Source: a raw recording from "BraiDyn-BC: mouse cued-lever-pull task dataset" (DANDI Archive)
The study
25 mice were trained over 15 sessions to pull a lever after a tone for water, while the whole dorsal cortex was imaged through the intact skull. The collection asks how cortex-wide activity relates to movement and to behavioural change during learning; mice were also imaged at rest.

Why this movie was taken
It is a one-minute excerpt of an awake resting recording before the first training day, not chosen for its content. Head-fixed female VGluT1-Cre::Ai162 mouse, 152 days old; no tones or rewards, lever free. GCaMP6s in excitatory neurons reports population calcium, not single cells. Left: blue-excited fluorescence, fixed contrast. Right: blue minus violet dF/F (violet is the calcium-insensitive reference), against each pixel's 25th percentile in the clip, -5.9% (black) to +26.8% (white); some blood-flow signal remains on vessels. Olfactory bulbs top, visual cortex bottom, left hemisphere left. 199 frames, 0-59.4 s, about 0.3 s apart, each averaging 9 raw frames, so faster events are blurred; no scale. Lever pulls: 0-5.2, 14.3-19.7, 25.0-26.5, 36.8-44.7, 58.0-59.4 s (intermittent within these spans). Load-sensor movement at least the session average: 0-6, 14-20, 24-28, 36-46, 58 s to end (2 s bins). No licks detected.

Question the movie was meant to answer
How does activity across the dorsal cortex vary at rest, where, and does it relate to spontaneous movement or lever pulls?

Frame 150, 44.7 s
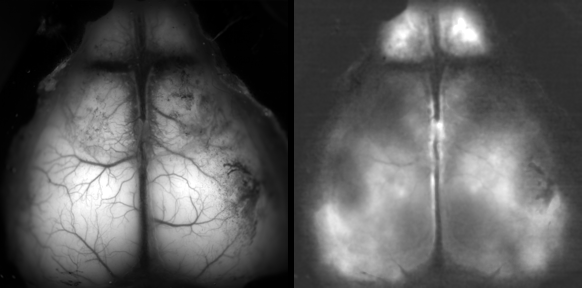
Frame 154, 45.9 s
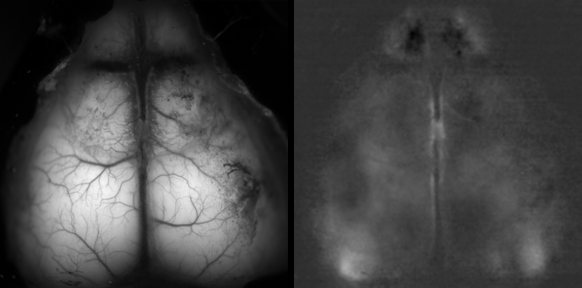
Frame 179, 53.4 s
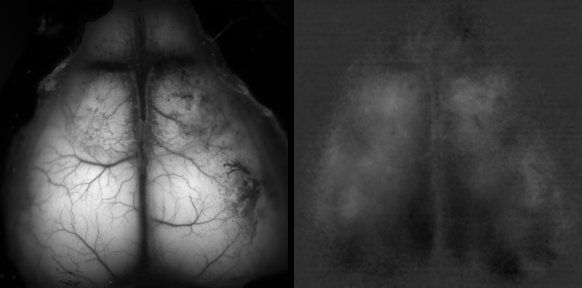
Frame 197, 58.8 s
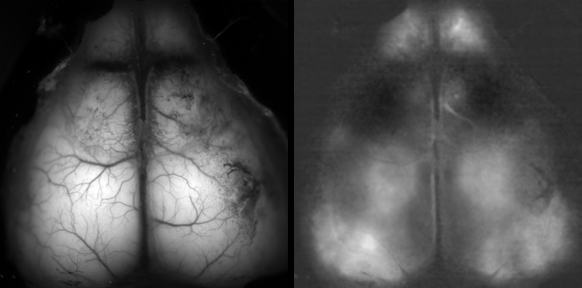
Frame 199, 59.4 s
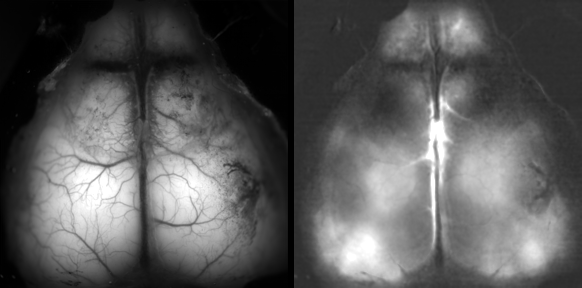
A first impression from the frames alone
A small left focus glows about 2 s before the fifth bout, then grows at the same site before the first pull. Seen: in the quietest stretch a faint compact spot with an oblique tail stands out on the left at 55.8 s; at 57.6 s the pre-pull focus is centred at nearly the same place, without an equal partner on the right. It lies anterior and lateral to the core that is brightest later in bouts (for example 27.0 and 40.5 s). Inference: a forelimb subfield engaged by preparation, a posture change or a small paw contact before the trunk and hindlimb map joins. The notes treat 55.8 s only as a faint strip and do not link the two.

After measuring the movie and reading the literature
One-sided cortical glow precedes one lever bout
In one resting mouse a small patch of left limb-related cortex glowed for 3-4 seconds and then flared at the same spot just before a lever pull, but this was seen before only one of four pull bouts, and similar one-sided patches also occurred without a pull.

The sequence occurs once: before 1 of 4 bouts with a usable lead-in here, and before 0 of 28 onsets in four other movies with the default filter. A narrower filter adds one onset in another mouse, on the right; a wider one misses even this event. The deciding test, paw video or raw lever trace, could not be run.

The observation itself is real. In a quiet stretch, a compact left glow with an oblique tail keeps its peak within a few pixels of (77,165) from 54.6 to 57.6 s, with a weak precursor at 53.4 s. It leads the 58.0 s pull by over 3 s, longer than the first reader thought. It is present in the blue signal before violet correction, in vessel-free pixels, without image shift. At 57.6 s it nearly doubles at the same place (best contrast 4.7 left, 2.1 right). One frame later the activity is bilateral and the left maximum lies at (96,187).

Several measurements weaken it. A more medial right focus coexists at 55.2-56.1 s and is briefly the stronger. Against the clip median the left spot is still positive but no longer the top left peak. The site is flat or negative before the other three bouts, and bout 2 opens on the opposite side. One-sided foci come and go without a pull, including in a mouse that never pulled. The average of 31 same-mouse task onsets shows no left-biased rise beforehand, though only 11 have a long lead-in.

Cause is untested. Forelimb identity rests on a day-11 pull response within about 6 px, which is bilateral, mixed with licking, and not reproduced on day 3. The lever faces the right paw, predicting the left hemisphere, but body load stays low. I favour a small unrecorded right-paw contact, posture change or movement (about 50%), with chance sequence next (about 35%).

Processing: blue-minus-violet subtraction is not the source, since uncorrected blue shows it. Averaging 9 raw frames blurs the last step: 57.6 s covers roughly 57.6-57.9 s, so growth may start with the paw movement itself. Slow GCaMP6s decay can lengthen a focus (established knowledge). The one-minute excerpt ends at 59.4 s, gives four usable bouts and cannot set a rate.

The nearest paper, PMC9671502, already reports a contralateral forelimb-cortex rise about 2 s before isolated spontaneous paw movements, with far larger counts. What remains new is one clear example of a fixed spot that persists and then grows in place.

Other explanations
1. Chance sequence of an ordinary spontaneous focus and a bout (about 35%). For: only 1 of 4 bouts, and 0 of 28 elsewhere with the default filter; a left focus at 45.3-47.7 s (81,161), just after bout 4, was 10 s from the next pull; a right focus at 49.2-51.3 s (188,176) was followed by none for 6.7 s; 10 one-sided episodes in the mouse that never pulled. Bout 2 opens with a focus on the other side, (206,160), 14.1-15.0 s. The narrow filter scores 5 of 75 control frames here, two of them (55.5, 55.8 s) in this same focus. Against: growth at 57.6 s lies within about 3 px of the earlier spot, and 0 of 75 control frames pass the default filter.
2. Preparatory activity without any concurrent movement (about 10%). For: published limb-cortex rise about 2 s before isolated spontaneous paw movements (PMC9671502). Against: absent before the other 3 bouts; no left-biased rise in the average of 31 same-mouse task onsets, of which only 11 have >=2.8 s of lead.
3. Residual blood flow, vessel, motion, baseline or display effect (about 5%). For: 39% of the disc is flagged as vessel; ranking of the spot depends partly on the baseline. Against: non-vessel pixels, uncorrected blue signal, no image shift.
4. Side bias from the dark defect on the right skull: unlikely as a full account, because right foci are seen, but it may weaken the right partner.

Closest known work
Nearest: PMC9671502 (Mitelut 2022, opened). Right-hemisphere forelimb and motor cortex rise about 2 to 1 s before isolated spontaneous left-paw movements (Fig. 8 caption and text); activity falls before rewarded pulls. Same: contralateral limb-area rise at a similar lead. Differs: averages over 96-557 events per mouse with paw video, area means. Left as new here: one example of a fixed spot that persists and then grows in place; not a rule.
PMC10097678 (passages opened): passive forelimb displacement activates contralateral forelimb S1 and, medially, M1. Same: limb subfield and a small paw displacement. Differs: imposed stimulus.
PMC12871110 (passages opened): cortical motifs and pre-movement correlation around spontaneous forepaw movements at rest. Differs: genotype comparison; no single one-sided focus in passages read.
PMC5328594 (abstract opening only): spontaneous cortical motifs in anaesthetised and awake animals; not pre-movement.
PMC12307678 (source, passages opened): onset-aligned task averages.

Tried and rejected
Image shift: none. Pure vessel artefact: not supported. A general pre-pull signature: not supported, 1 of 4 here and 0 of 28 elsewhere by default filter. A permanent left bias at this site: rejected, left-minus-right is negative through most of bouts 1 and 2. Clean forelimb localiser from left-right difference at task pulls: failed (day 3 asymmetry peak at the search-box edge, responses bilateral). Limits of the matched test: it depends on the filter (the wide one misses even this event); its thresholds were chosen after seeing the event; 2 movies give only 2-3 control frames. The looser episode finder shows existence, not rates. Midline estimates for the main movie range from 140 to 145 px, so mirror values differ slightly between checks.

